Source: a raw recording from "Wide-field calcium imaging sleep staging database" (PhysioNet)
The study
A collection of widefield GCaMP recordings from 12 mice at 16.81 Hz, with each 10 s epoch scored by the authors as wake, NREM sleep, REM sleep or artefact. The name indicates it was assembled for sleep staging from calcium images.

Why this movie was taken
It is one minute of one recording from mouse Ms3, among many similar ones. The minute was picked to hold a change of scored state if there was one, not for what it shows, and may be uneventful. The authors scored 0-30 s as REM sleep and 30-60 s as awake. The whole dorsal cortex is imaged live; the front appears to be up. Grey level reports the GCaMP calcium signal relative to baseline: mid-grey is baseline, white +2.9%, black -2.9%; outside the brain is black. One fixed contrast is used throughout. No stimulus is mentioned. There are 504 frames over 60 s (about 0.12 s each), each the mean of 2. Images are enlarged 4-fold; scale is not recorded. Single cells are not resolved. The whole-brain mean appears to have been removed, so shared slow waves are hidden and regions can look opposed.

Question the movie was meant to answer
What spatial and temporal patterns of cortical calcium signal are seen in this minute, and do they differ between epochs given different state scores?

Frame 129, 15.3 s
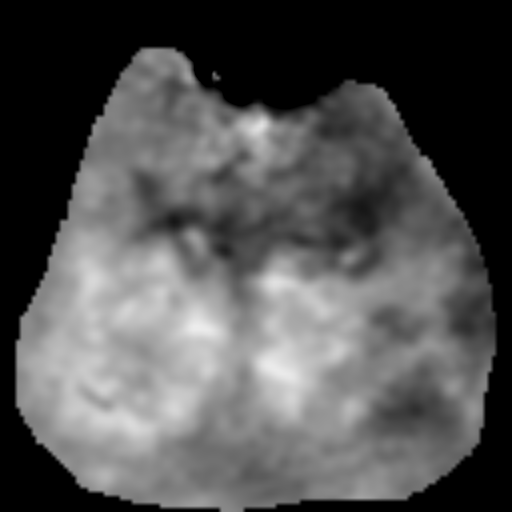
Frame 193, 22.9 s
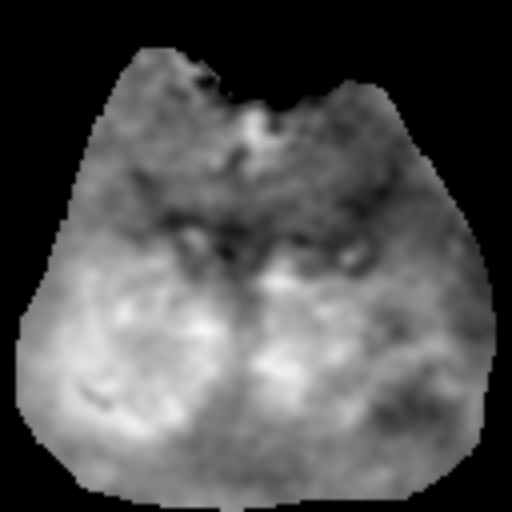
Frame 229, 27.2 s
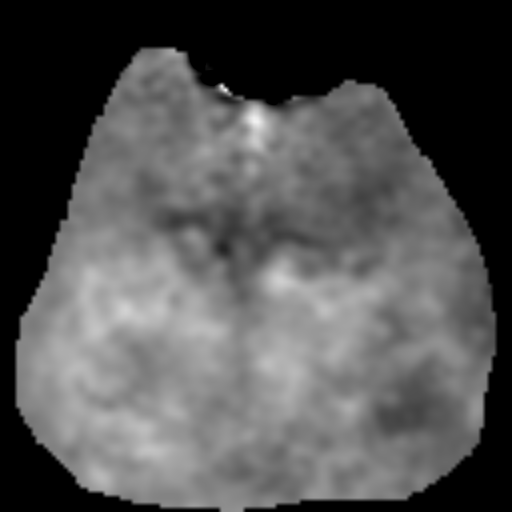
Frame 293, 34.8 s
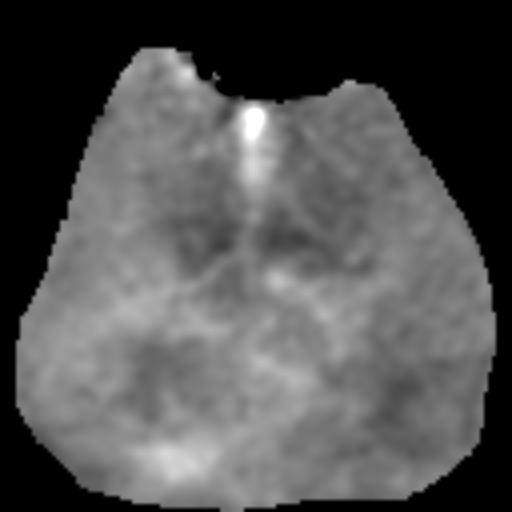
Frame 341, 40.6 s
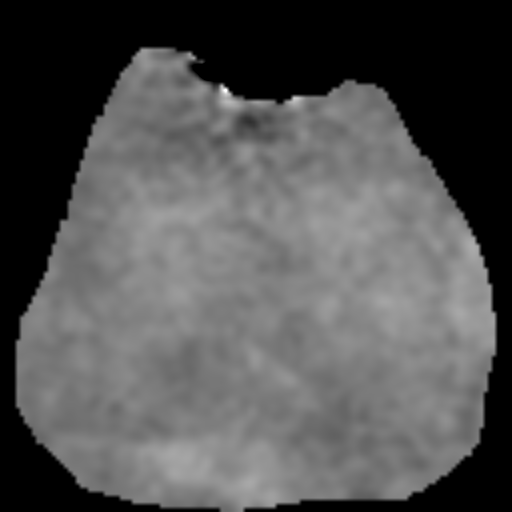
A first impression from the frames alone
The REM-scored map is lost in two quick steps with a plateau or slow decline between them. Seen: the strong posterior-high map at 23.9 s loses about two fifths of its contrast by 27.2 s, keeps roughly a third until 34.8 s, and mostly disappears between 35 and 36 s. Neither step falls on the scored 30 s boundary. Established: noradrenaline, acetylcholine and muscle tone need not change together on leaving REM, and arterioles constrict after REM. Inference: the cortex may leave REM in stages, with an intermediate state of several seconds that 10 s scoring cannot represent. Residual blood-volume signal could supply one of the steps.

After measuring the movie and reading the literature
REM cortical map fades unevenly on waking
In the one REM-to-wake event available, from one mouse, the brain-surface map of REM sleep faded over about 12 seconds with two faster drops and a slower stretch between them, but the first drop overlaps a burst of image change and the second is about as large as swings of the same map in this mouse while scored awake, so waking in stages is not shown.

Staged waking cannot be claimed from this recording: it holds one REM-to-wake event (1 of 1, one mouse), no other listed movie contains REM, and EEG, EMG and blood-volume signals are unavailable. The one decisive statistical comparison that could be made, against wake-period fluctuations, did not favour it.

What is seen is this. During REM the relative calcium map is steady: posterior and medial cortex high, frontal and medial motor cortex low, each second matching the average with r 0.95-0.99 until about 25 s. It then fades over about 12 s, across the scored 30 s boundary. Its amplitude falls from 1.08 to 0.58, declines to 0.41, and drops to 0.09 between about 34.6 and 36 s. The drops centre near 26-27 and 35.3-35.5 s, and survive removal of the front midline, rear patch and rim. Display saturation did not cause them.

The first drop is compound and overlaps the movie's largest frame-to-frame change; that this is movement is inference. Four of seven regions follow the two-drop shape; three do not.

Against a smooth decline with REM-period noise, a plateau and second drop of this size are rare (p at most 0.009). Against this movie's own wake fluctuations they are common (p 0.44-0.65). While scored awake, the same map in this mouse swings by 0.29-0.30 in another movie and 0.25-0.30 later in this one, against 0.31-0.32 for the second drop. Two larger-seeming comparisons do not count as ordinary fluctuation: the 0.41 drop in Ms3_fc4 ends a NREM-scored episode, and the 0.28 swing in Ms3_fc2 is a jolt. The NREM-scored episode held 0.28-0.34 of the REM map, near the intermediate level here, so a brief NREM-like interlude is possible.

The intermediate map also carries a midline and rear pattern seen in an awake movie of the same mouse after a burst (partial r 0.59; flipped control 0.16), but this does not explain inner cortex. Measured shifts are too small for the first drop; at the second they are unreliable. Residual blood volume, which reverses within seconds of waking from REM (PMC7758068), remains open. Removing the whole-brain mean could alter the shape and cannot be undone.

The REM map itself is known (PMC9653484). What is left as new is one unreplicated time course of its loss. Many REM-to-wake transitions aligned to EMG, with haemoglobin correction, would decide.

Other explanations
(1) Staged departure from REM with a real intermediate state, about 18%. For: both drops in inner cortex; significant against REM noise; step maps reliable and not identical (full-mask cross r 0.53, disattenuated 0.65; inner 0.76, 0.81); the intermediate level (0.41-0.45) is near the level of the one NREM-scored episode of the same mouse (0.28-0.34), which also ended in a sharp drop, so a brief NREM-like or drowsy interlude is possible. Against: one event, no EEG/EMG, two awake swings of nearly the same size, wake-noise p 0.44-0.65.
(2) Residual blood volume as the main cause of two drops, about 20%. For: PMC7758068 reports large REM blood volume reversing within seconds of waking; the fine, vessel-like part of the map trails the smooth part (0.37 vs 0.16 at 35.5 s). Against: both parts show both drops at similar times, and an 8 s gap is long against the 1-1.5 s haemodynamic lag in that paper.
(3) Image shift, misregistration or processing as the whole cause, about 12%. For: step 1 coincides with the burst; in Ms3_fc2 a jolt at 28 s left an offset map that dropped near 42.5 s; removing the whole-brain mean could turn a shared step into map change if the removal was not uniform, which cannot be tested. Against: measured shift stays at or below 0.16 px through step 1 (injected 0.5 px recovered as 0.50); no frame-change spike at step 2, though the shift estimate there (-0.33 px) is unreliable; fc2 jolt and drop maps correlate only 0.09-0.27 with the maps here.

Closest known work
Nearest: PMC9653484 (Nat Commun 2022; opened, selected passages). SAME: cortex-wide calcium imaging with global signal removal; occipital/retrosplenial-high, motor-low REM map; NREM switching between REM-like and REM-opponent patterns, as in the NREM-scored epoch of Ms3_fc4. DIFFERS: the passages read analyse NREM-to-REM; none gives the time course of leaving REM for wake.
PMC7758068 (eLife 2020; opened, selected passages). SAME: reversal within seconds on waking from REM (captions of Figure 4E and G suggest the averages are plotted). DIFFERS: blood volume and arteriole diameter, averaged over events; no map and no two steps in the passages read.
PMC9099715 (locus coeruleus review): not opened, listing only.
Left as new: one unreplicated time course of the REM map across waking, with two faster drops.

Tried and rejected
A single step at the 30 s boundary: rejected. Two identical whole-map steps: rejected by region and map comparison. The second step as only the end of the post-movement pattern: suggested by a regression with a circular mid-window map, withdrawn because the independent fc2 map did not remove the steps in inner cortex. Two-sigmoid BIC as proof: rejected; exponential plus autocorrelated noise often gives the same gain (p 0.47 REM noise, 0.73 wake noise), though a ramp with REM noise seldom does (p 0.03). My first claim that swings of 0.28-0.41 in other Ms3 movies are ordinary fluctuation: narrowed, since the largest are a NREM-scored episode and a jolt. Saturation as cause: rejected. Repeated frames: none identical as decoded. A sixth movie was refused.

